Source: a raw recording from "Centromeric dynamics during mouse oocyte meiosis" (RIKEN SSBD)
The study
The project holds confocal time-lapses of mouse oocytes on SUMO, PIAS ligases, Sgo2 and PP2A at centromeres, and on centromeric cohesion. Other movies in the set show oocytes expressing PIAS1 fused to CENP-C, or a dominant-negative (C350S) PIAS1 with or without CENP-C.

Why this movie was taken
It is one of several recordings of oocytes expressing mNeonGreen-CENP-C with no PIAS1 part; they probably serve as the comparison for the PIAS1 fusions, but the record does not say so. Left panel: fluorescence, a maximum projection of 10 planes 2.7 µm apart; green is mNeonGreen-CENP-C (CENP-C is a centromere protein), magenta is H2B-mCherry (chromosomes). Right panel: transmitted light, middle plane only. Field 30 µm, 0.068 µm per pixel; 59 frames about 15 min apart, 0 to 872.7 min. The meiotic stage at the first frame and any drug or release time are not recorded. Nine frames are missing and black. Whole-field jumps are probably the microscope re-centring. Images are smoothed, gamma 0.8, with fixed contrast per channel and bleaching uncorrected; depth is lost in the projection, and 15 min gaps can hide fast steps.

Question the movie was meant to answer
How do the chromosomes and the CENP-C signal behave over time in an oocyte expressing this fusion?

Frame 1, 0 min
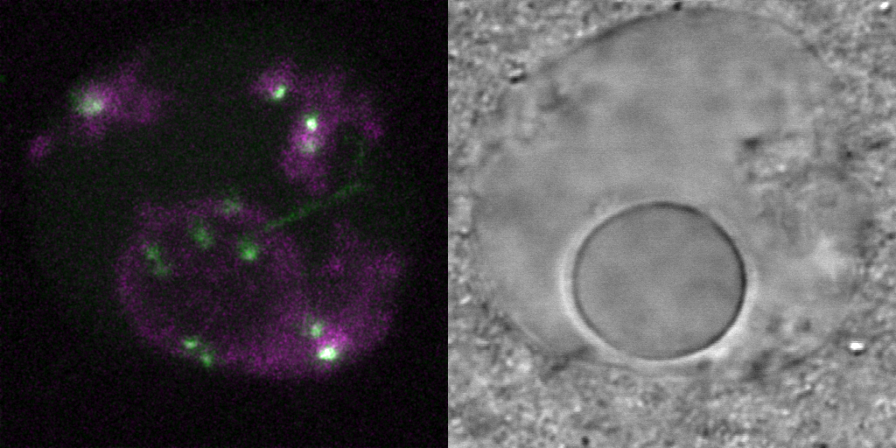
This mouse oocyte is still in prophase I, with its germinal vesicle (nucleus) intact. Transmitted light shows the smooth nucleoplasm, about 26 µm across, bounded from granular cytoplasm, and a single large nucleolus of about 11-12 µm. Mouse oocytes carry 20 bivalents, each a pair of homologues held together by crossovers and cohesin. On resumption, CDK1 activity normally breaks down the envelope, chromosomes condense, and a spindle forms without centrosomes. Kinetochores, built partly on CENP-C, then attach to microtubules, and cohesin cleavage on the arms separates homologues while centromeric cohesin, protected by Sgo2-PP2A, keeps sisters together.

H2B-mCherry shows decondensed chromatin: a diffuse shell over the nucleolus plus clumps at the nuclear periphery, so the nucleolus seems only partly surrounded. mNeonGreen-CENP-C forms roughly a dozen foci, fewer than the 40 expected sister-centromere pairs. This fits mouse centromeres clustering in chromocentres and around the nucleolus, although projection also merges spots. The brightest foci sit in dense H2B patches, while those over the nucleolus are fainter. A thin CENP-C-positive strand with little H2B runs straight for about 7 µm from over the nucleolus toward the nuclear edge, then bends and continues more faintly for about 4 µm. It may be an assembly of excess fusion protein or a stretched fibre inside the nucleus. In projection it could also lie on the envelope, where mouse oocytes stretch their microtubule-organising centres (MTOCs) into ribbons before breakdown (PMC4501430).

The recording can show whether this oocyte resumes meiosis and whether the fusion stays at centromeres as chromosomes condense and segregate.

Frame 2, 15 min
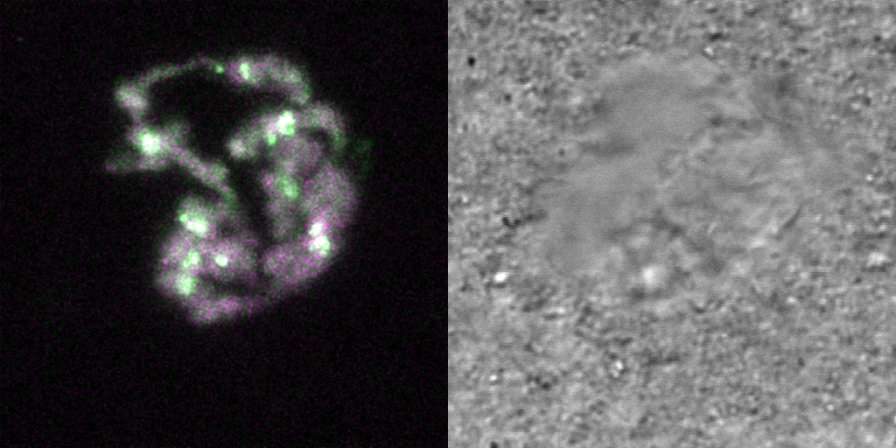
The oocyte has left prophase I arrest: within this 15 min gap its germinal vesicle has broken down. The smooth envelope outline and the nucleolus are gone, and granular cytoplasm is closing in on an irregular remnant of clear nucleoplasm. CDK1 activation probably drove this, since its phosphorylation normally disassembles lamina, pores and nucleolus.

The chromatin has drawn in from about 25 to 17-18 µm across and become brighter, thicker strands and loops, as expected of condensation, but individual bivalents are not yet resolved. The compact mass with gaps probably includes chromatin that lay over the nucleolus.

mNeonGreen-CENP-C keeps bright, partly clustered foci, but now also coats the chromatin between them, where H2B patches earlier showed little of it; the signal on chromatin away from foci, relative to H2B, has risen nearly threefold. The faint nucleoplasmic haze has faded, so soluble fusion probably both bound chromatin and diluted into cytoplasm; excess expression may promote the arm binding. The straight strand is no longer visible, but a small, faint CENP-C patch with little H2B, about 3 µm long, lies just outside the chromatin. The strand could have dissolved, been drawn into the mass or, if it lay on the envelope, been carried inward as this patch.

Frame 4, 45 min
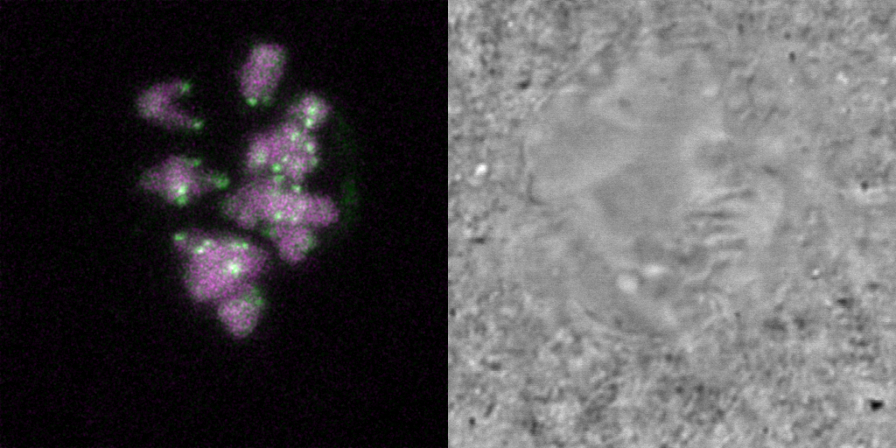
The oocyte has moved into early prometaphase I: its chromatin mass has condensed and broken up into separate bivalents and small clumps. One V-shaped bivalent carries CENP-C at both tips. That fits telocentric mouse homologues, with a centromere at each outer end and the link, probably a chiasma, near the bend.

The clustered CENP-C patches resolved into small dots, first as tight groups and then spread out, so centromeres are leaving their chromocentres. About 25 are distinguishable, and projection probably hides others. The arm coating remains strong: relative to H2B it has dropped by only about a quarter since 15 min. The fusion is therefore leaving the arms slowly, through release or exchange.

On peripheral bivalents the dots often face inward, perhaps drawn by early microtubules or left over from earlier centromere clustering. Granule-free cytoplasm surrounds the chromosomes, with ridges beside some of them that may be fibres or membranes. No plate has formed.

Off the chromosomes, CENP-C formed a conspicuous curved, partly double line about 12 µm long at 30 min, bordering one side of the chromatin mass; by 45 min it is shorter and fainter. Its ribbon shape beside the former nucleus fits material on envelope remnants or on the MTOC ribbons that mouse oocytes form there (PMC4501430), though excess fusion assembling on its own is also possible.

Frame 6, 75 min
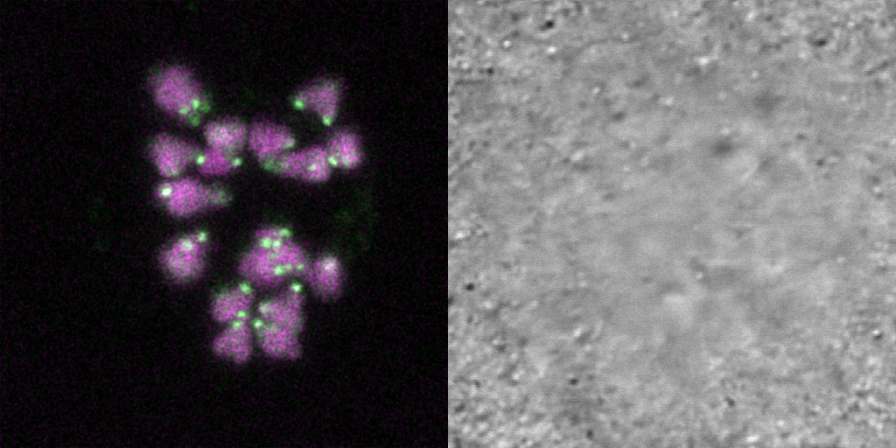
The oocyte is still in early prometaphase I, finishing the separation of its bivalents without yet aligning them. The crowded groups have opened into about 15 compact H2B bodies, some probably still overlapping bivalents. The set remains roughly 20 µm long, so the chromosomes have mainly resolved and rearranged, probably through continued condensin-driven compaction plus pushing by early microtubules.

The bivalents now surround a chromosome-free centre, and many CENP-C foci still face it. In other mouse oocytes, chromosomes at this stage lie on the surface of a central microtubule mass. This may be the same arrangement, but tubulin is unlabelled. A V-shaped bivalent has both centromeres pointing inward, so its homologues do not look bi-oriented.

CENP-C stays in sharp terminal foci, indicating stable centromere retention, while the arm coating is still clear: relative to H2B it keeps about 60% of its level at 15 min. The off-chromatin arc condenses into a shorter patch at 60-75 min and loses about half its peak brightness, and a fainter trace appears on the opposite side of the chromosomes. That assembly is probably breaking up, and material on both sides would fit MTOC fragments being shared between future poles. Transmitted light no longer shows ridges or a clear nucleoplasm border, as nuclear remnants blend into cytoplasm.

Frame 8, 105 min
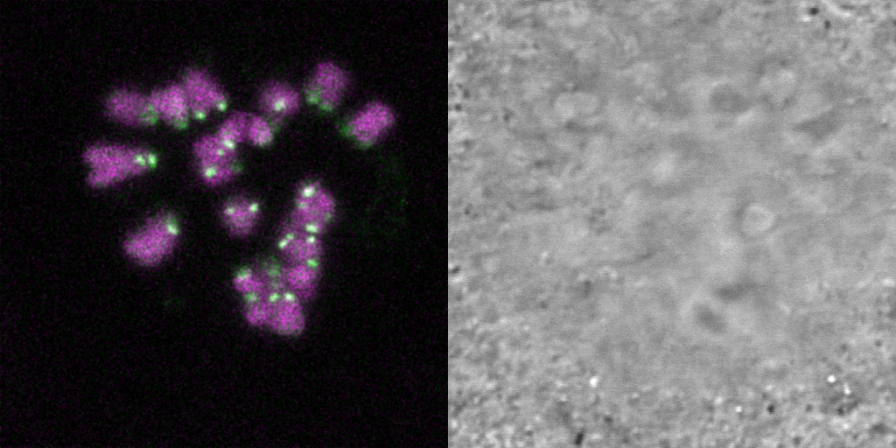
The oocyte remains in prometaphase I, and its bivalents have spread apart: the set has widened from about 14 to 21 µm while its length changed little, with no plate forming. Some of this could be rotation of the array in projection.

Peripheral bivalents now point their CENP-C ends inward more consistently, with H2B-rich arms trailing outward. In other mouse oocytes, growing microtubules carry chromosomes outward, and kinetochores associate with the spindle surface while arms face away. The same is probable here, though the spindle is unlabelled. One small central bivalent carries two foci about 1.6 µm apart on the same side, and an elongated one has a close pair at one tip; neither looks stretched between opposite poles, so stable bi-orientation is not evident.

CENP-C foci stay sharp while the arm coating recedes clearly, by about a quarter relative to H2B since 75 min, so the foci stand out more against the arms. The off-chromatin CENP-C has spread into a looser group of faint spots on one side. Many chromosomes now appear as bodies in transmitted light, within cytoplasm still largely free of granules.

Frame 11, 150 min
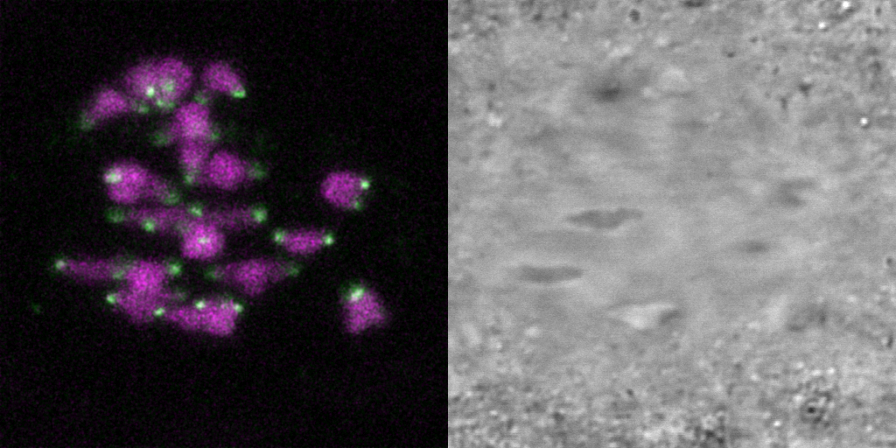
The oocyte's spindle has probably become bipolar, and many bivalents are now being pulled toward opposite poles. A few gained outer foci on both sides by 135 min. Now several are drawn out along one shared axis with a CENP-C focus at each end, about 3.5 µm apart on a small isolated bivalent and 5 µm on a larger one. The inward-facing, ring-like arrangement is gone. Homologous kinetochores thus appear to engage opposing microtubules while chiasmata and arm cohesion resist, leaving H2B thickest mid-bivalent and thin toward the tips. Transmitted light supports this with spindle-shaped bodies lying parallel, though the spindle itself is unlabelled.

Congression is incomplete. Two bivalents lie apart on one side: one has both foci on its outer edge, the other has them grouped at one end, which fits mono-orientation or attachments still being corrected. No tight plate exists.

CENP-C stays focused at the tips under apparent tension, so the fusion remains centromeric. The off-chromatin signal has become small, faint spots scattered on both flanks of the set, most evident at 120-135 min; this would fit pole material sorting to two sides as the spindle becomes bipolar, but no pole marker confirms it.

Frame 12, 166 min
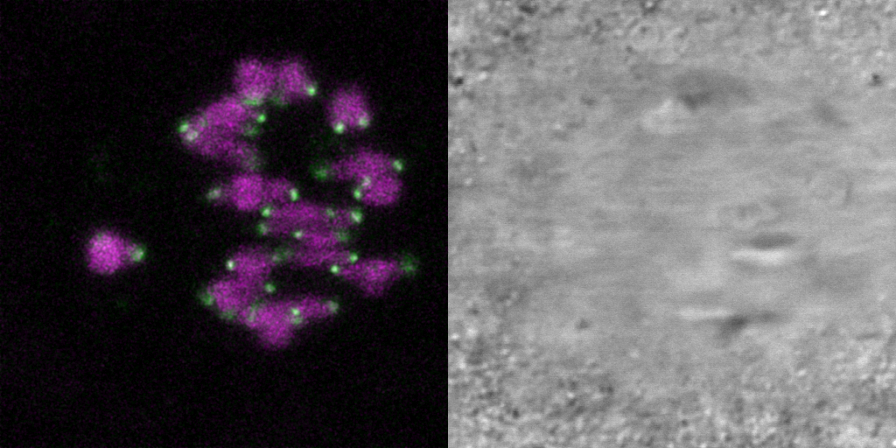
The oocyte is gathering its bivalents toward the middle of a probably bipolar spindle, though not all of them. Leaving out the outliers at each time, the set has narrowed along the shared stretch axis from about 19 to 16 µm, while staying nearly 20 µm across it. The two bivalents that lay apart at 150 min no longer do, but a different position is now occupied: one bivalent lies about 3 µm outside the group on the opposite side, so the total spread, about 22 µm, has not changed. Balanced kinetochore pulling and chromosome-arm pushing probably both contribute, though projection could alter the apparent width.

Several central bivalents now lie side by side with CENP-C foci at opposite ends, about 5-6 µm apart, which supports bi-orientation with homologues still linked. Fine streaks parallel to them in transmitted light fit spindle fibres.

Attachment is not complete. The straggler's visible CENP-C is at its inner end and its arms point outward, as expected if its kinetochores face the spindle, although an approach to the plate is also possible. Another bivalent, at the edge, has both foci on one side. The 15 min gap prevents tracing the straggler to a particular earlier bivalent. CENP-C remains centromeric.

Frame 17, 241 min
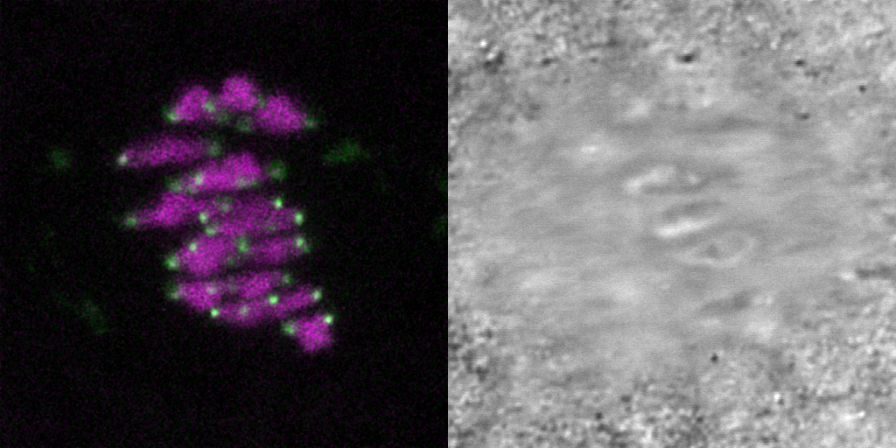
The oocyte has brought its bivalents into a loose metaphase-like band, but not by steady congression. The straggler seems to have joined the set by 181 min. Single bivalents then lay well off the band, one on one side at 196 min and another on the opposite side at 211 min, before 226 min showed a more continuous band. Both were drawn out about 6.5 µm with CENP-C at each end, so stretched, apparently bi-oriented bivalents can still be off-centre, probably because unequal pulling moves them or attachments are still being corrected.

The band is now oblique and staggered, with all homologues still apparently joined, so anaphase has not begun. Bivalents at its edges hold two foci separated along the stretch axis while their arms bulge outward; this suits bi-orientation on the spindle surface and weakens my earlier doubt about the edge bivalent.

The off-chromosome CENP-C, scattered spots until 166 min, gathers from 181-196 min into larger patches flanking both sides of the band, and these brighten by 241 min. Mouse oocytes regroup their scattered MTOC fragments into two poles as the spindle forms (PMC4501430), so this may be excess fusion on pole material; cytoplasmic assemblies excluded from the spindle remain possible.

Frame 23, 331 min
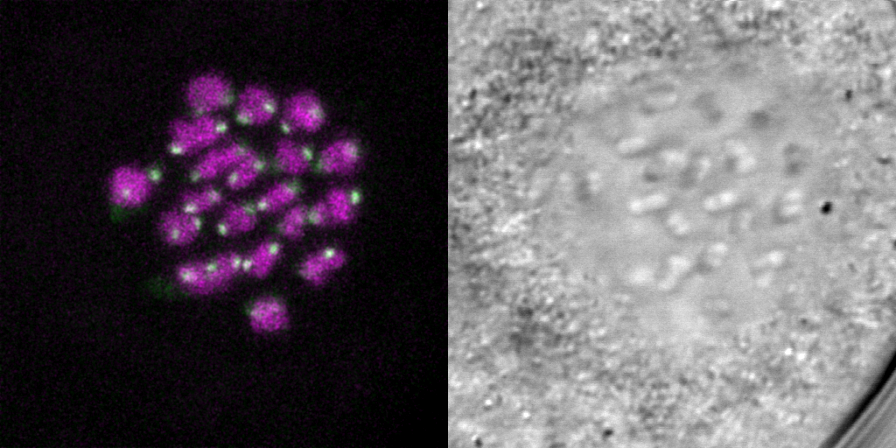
The oocyte is still in metaphase I, and its spindle has probably tilted, turning the chromosome plate toward the viewer. The band opened gradually between 256 and 316 min, then became a nearly round array about 17 µm across by 331 min. About 20 H2B bodies are now distinguishable, many with two CENP-C foci. This matches the expected bivalent number, so homologues still appear joined and anaphase has not begun.

Projected spacing between paired foci fell from about 6 to 2-3 µm, with the largest step after 316 min. Foreshortening explains this, the chromosome spreading and the loss of fibre-like streaks in a rounded clear zone. Relaxed kinetochore tension with plate loosening would also shorten bivalents, and cannot be excluded.

The flanking CENP-C patches have drawn closer to the chromosomes or disappeared, as expected if material near the poles rotated over them. Tilt may also have contributed to the staggered band I described at 241 min. The fusion remains in sharp centromeric foci.

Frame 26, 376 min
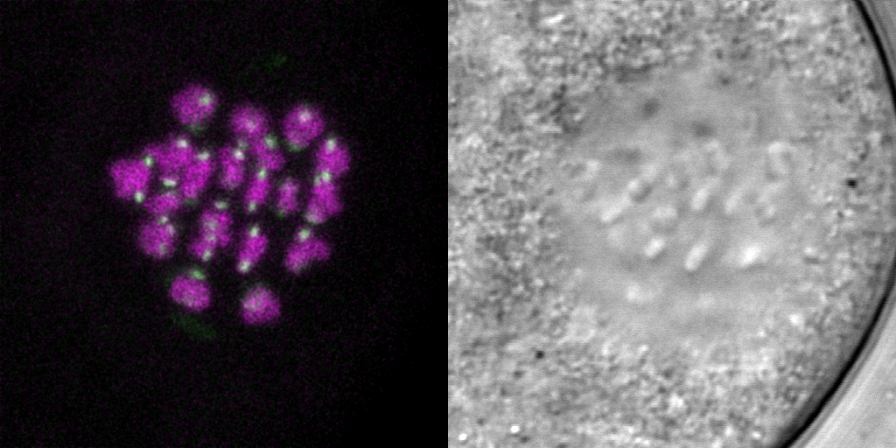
The oocyte is still in metaphase I, with its whole spindle probably turning as one unit. The shared axis of the paired CENP-C foci swings about 40° in projection by 376 min, while neighbouring bivalents stay roughly parallel. About 20 H2B bodies remain in a 16 µm array, and paired foci are still 2-3 µm apart, so homologues appear joined and anaphase has not begun. The short spacing shows no return to the earlier side-on view, although lower tension remains possible.

Faint CENP-C patches are again visible on opposite sides, about 18 µm apart, on a line that turned with the bivalents. This favours material near the spindle poles over randomly placed cytoplasmic assemblies.

The nearest cortex is now about 14-15 µm from the array centre, down from roughly 17 µm. Mouse meiosis I spindles normally migrate outward by actin-driven forces; this may be early migration, but oocyte rotation or focal-plane change could also explain it.

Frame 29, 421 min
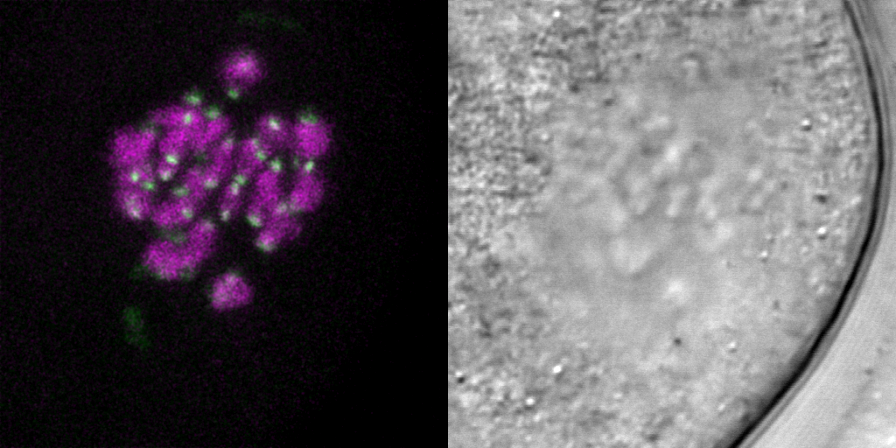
The oocyte is still in metaphase I, and its spindle seems to be rocking. The axis of the bivalents swings about 20° one way by 391 min, stays near there at 406 min, then swings back by 421 min. The line between the two off-chromosome CENP-C patches follows it, strengthening their link to the poles.

The patches move steadily apart, from about 18 to 23 µm, and foci on one slender bivalent widen from roughly 2.4 to 3 µm by 391-406 min. The spindle is probably tilting back toward side-on, which would also make bivalents overlap again as they do here, although pole-to-pole elongation remains possible.

One bivalent has separated poleward from the group by 406 min and another lies apart on the opposite side at 421 min. The first has a CENP-C focus facing the group; both fit unequal pulling or residual tilt. No two chromosome sets form, so anaphase has not begun. The cortex stays about 14-15 µm away, giving no further support for migration.

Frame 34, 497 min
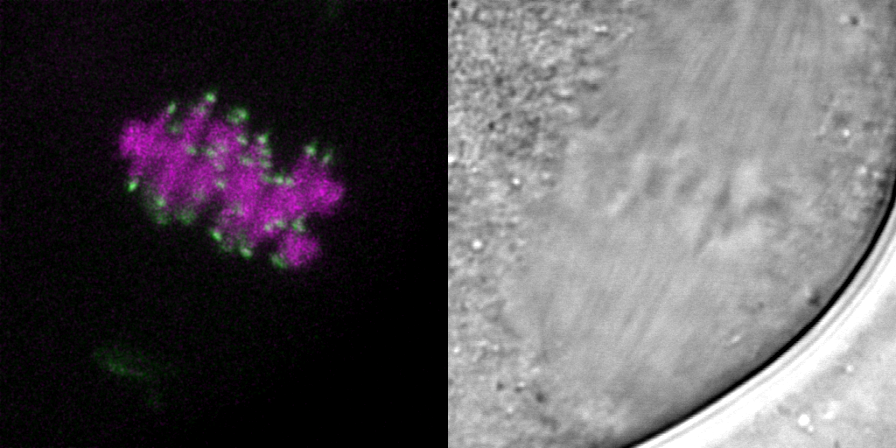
The oocyte now holds a true metaphase I plate, seen side-on. By 481 min, after an hour without usable frames, all bivalents, including the two outliers, had joined one band; at 497 min it is about 17 µm long. CENP-C foci line both poleward faces, mostly 5-8 µm apart, with H2B continuous between them. Homologues therefore seem bi-oriented under tension, still held by chiasmata and arm cohesion; anaphase has not begun.

Transmitted light shows fibre bundles converging away from both sides of the plate, consistent with a bipolar spindle. The CENP-C patches lie along these bundles, nearly 28 µm apart, further supporting association with the pole regions. Return to side-on favours tilt over lost tension for the earlier short spacing, though real elongation may contribute.

The plate and fibres swing together by about 25-30° after 481 min, as the cortex also changes orientation, so oocyte rotation may contribute. One patch is now 6-7 µm from the cortex, versus about 13 µm at 421 min, but the plate is only slightly closer, so migration remains uncertain.

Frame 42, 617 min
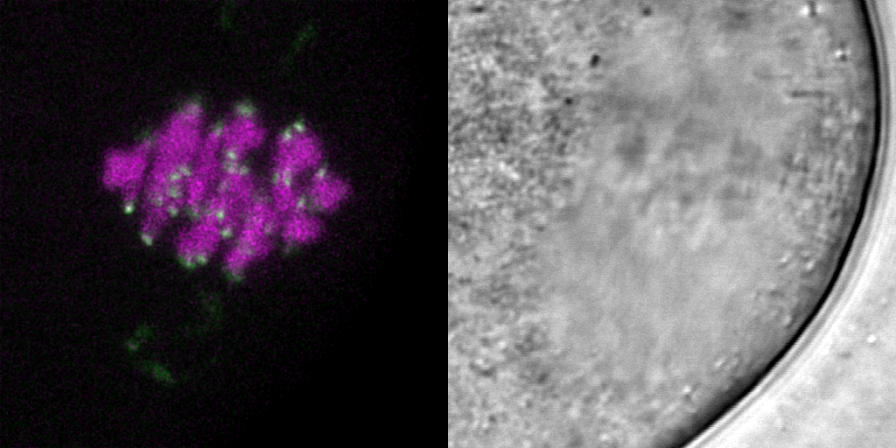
The oocyte remains in metaphase I, about ten hours after nuclear breakdown, with homologues still joined on a spindle that is probably tilting again. Until 557 min the plate stays side-on, with CENP-C along both poleward faces; one bivalent juts poleward at 557 min, consistent with a brief pulling imbalance. From 572 min the array broadens along the spindle axis, from roughly 7.5 to 10 µm, foci appear across its interior and a gap opens beside several edge bivalents, as spindle fibres fade from the transmitted-light plane. No two separating sets form, so this is not anaphase; some plate loosening could contribute.

The off-chromosome CENP-C supports tilt: one patch changes from a bar into paired bars, then a curved arc. That fits material arranged around a broad pole, where mouse oocytes gather their MTOCs (PMC4501430).

The array stays about 13 µm from the cortex, its axis roughly parallel to it, with granules more evident between them from 542 min. Further migration is not supported.

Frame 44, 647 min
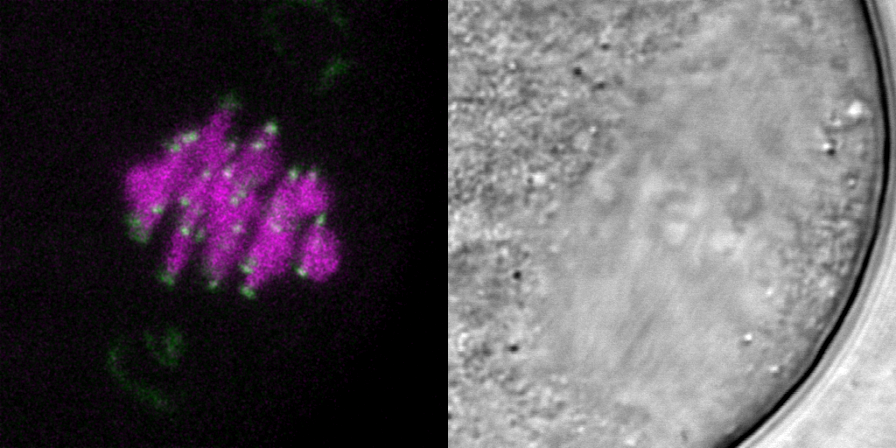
The oocyte is still in metaphase I about 10.5 hours after nuclear breakdown, with the bivalents under tension. They lie as parallel rods, with CENP-C foci on both poleward edges, many apparent pairs about 7 µm apart and H2B continuous between them. Fibre-like streaks parallel to the rods are again clear in transmitted light, so the spindle may have turned slightly back toward side-on. The array is no narrower than at 617 min, about 10 µm along the spindle axis, and foci remain in its interior, so any turn is small and some tilt or staggering persists.

One bivalent juts toward a pole at 632 min, with a faint CENP-C focus at its tip, but none stands so clear of the array by 647 min. This fits a corrected pulling imbalance, though rotation could also hide it.

CENP-C now outlines incomplete rings about 5 µm across at both ends of the spindle, strengthening the case for material around broad poles; no MTOC marker confirms it.

The plate remains about 13 µm from the cortex, without migration. Anaphase is late: in one control strain, oocytes extruded the polar body 7.5-9.5 hours after nuclear breakdown (PMC2082075). APC/C probably remains restrained; checkpoint signalling, fusion expression or imaging stress could contribute.

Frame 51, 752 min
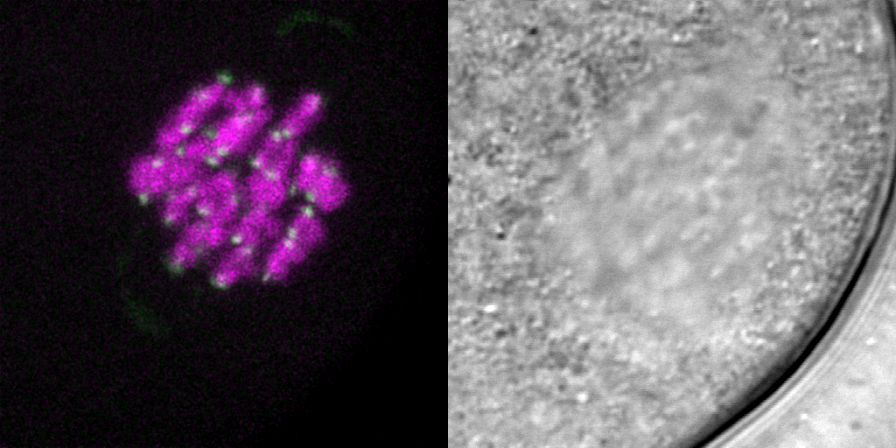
The oocyte is still in metaphase I, more than 12 hours after nuclear breakdown, with its spindle probably tipping again toward an oblique view. The plate stays side-on at 662 min, then opens gradually into a nearly round array about 14-15 µm across, with gaps between parallel bivalents. Transmitted light fits this: fibre streaks fade and the chromosomes appear as separate bodies in a rounder clear zone.

Several isolated bivalents still hold CENP-C foci about 3.5-5 µm apart with H2B continuous between them, so these homologues remain joined; overlap hides others. No two sets separate. The arcs near the poles approach only from about 24 to 22 µm, less than the pair spacing shortens, so plate loosening or lower tension may add to the tilt.

These arcs fade, perhaps by leaving the imaged depth, dispersing or bleaching, while centromeric foci persist. The array remains about 13 µm from the cortex, and the prolonged metaphase now looks more like an arrest than a modest delay.

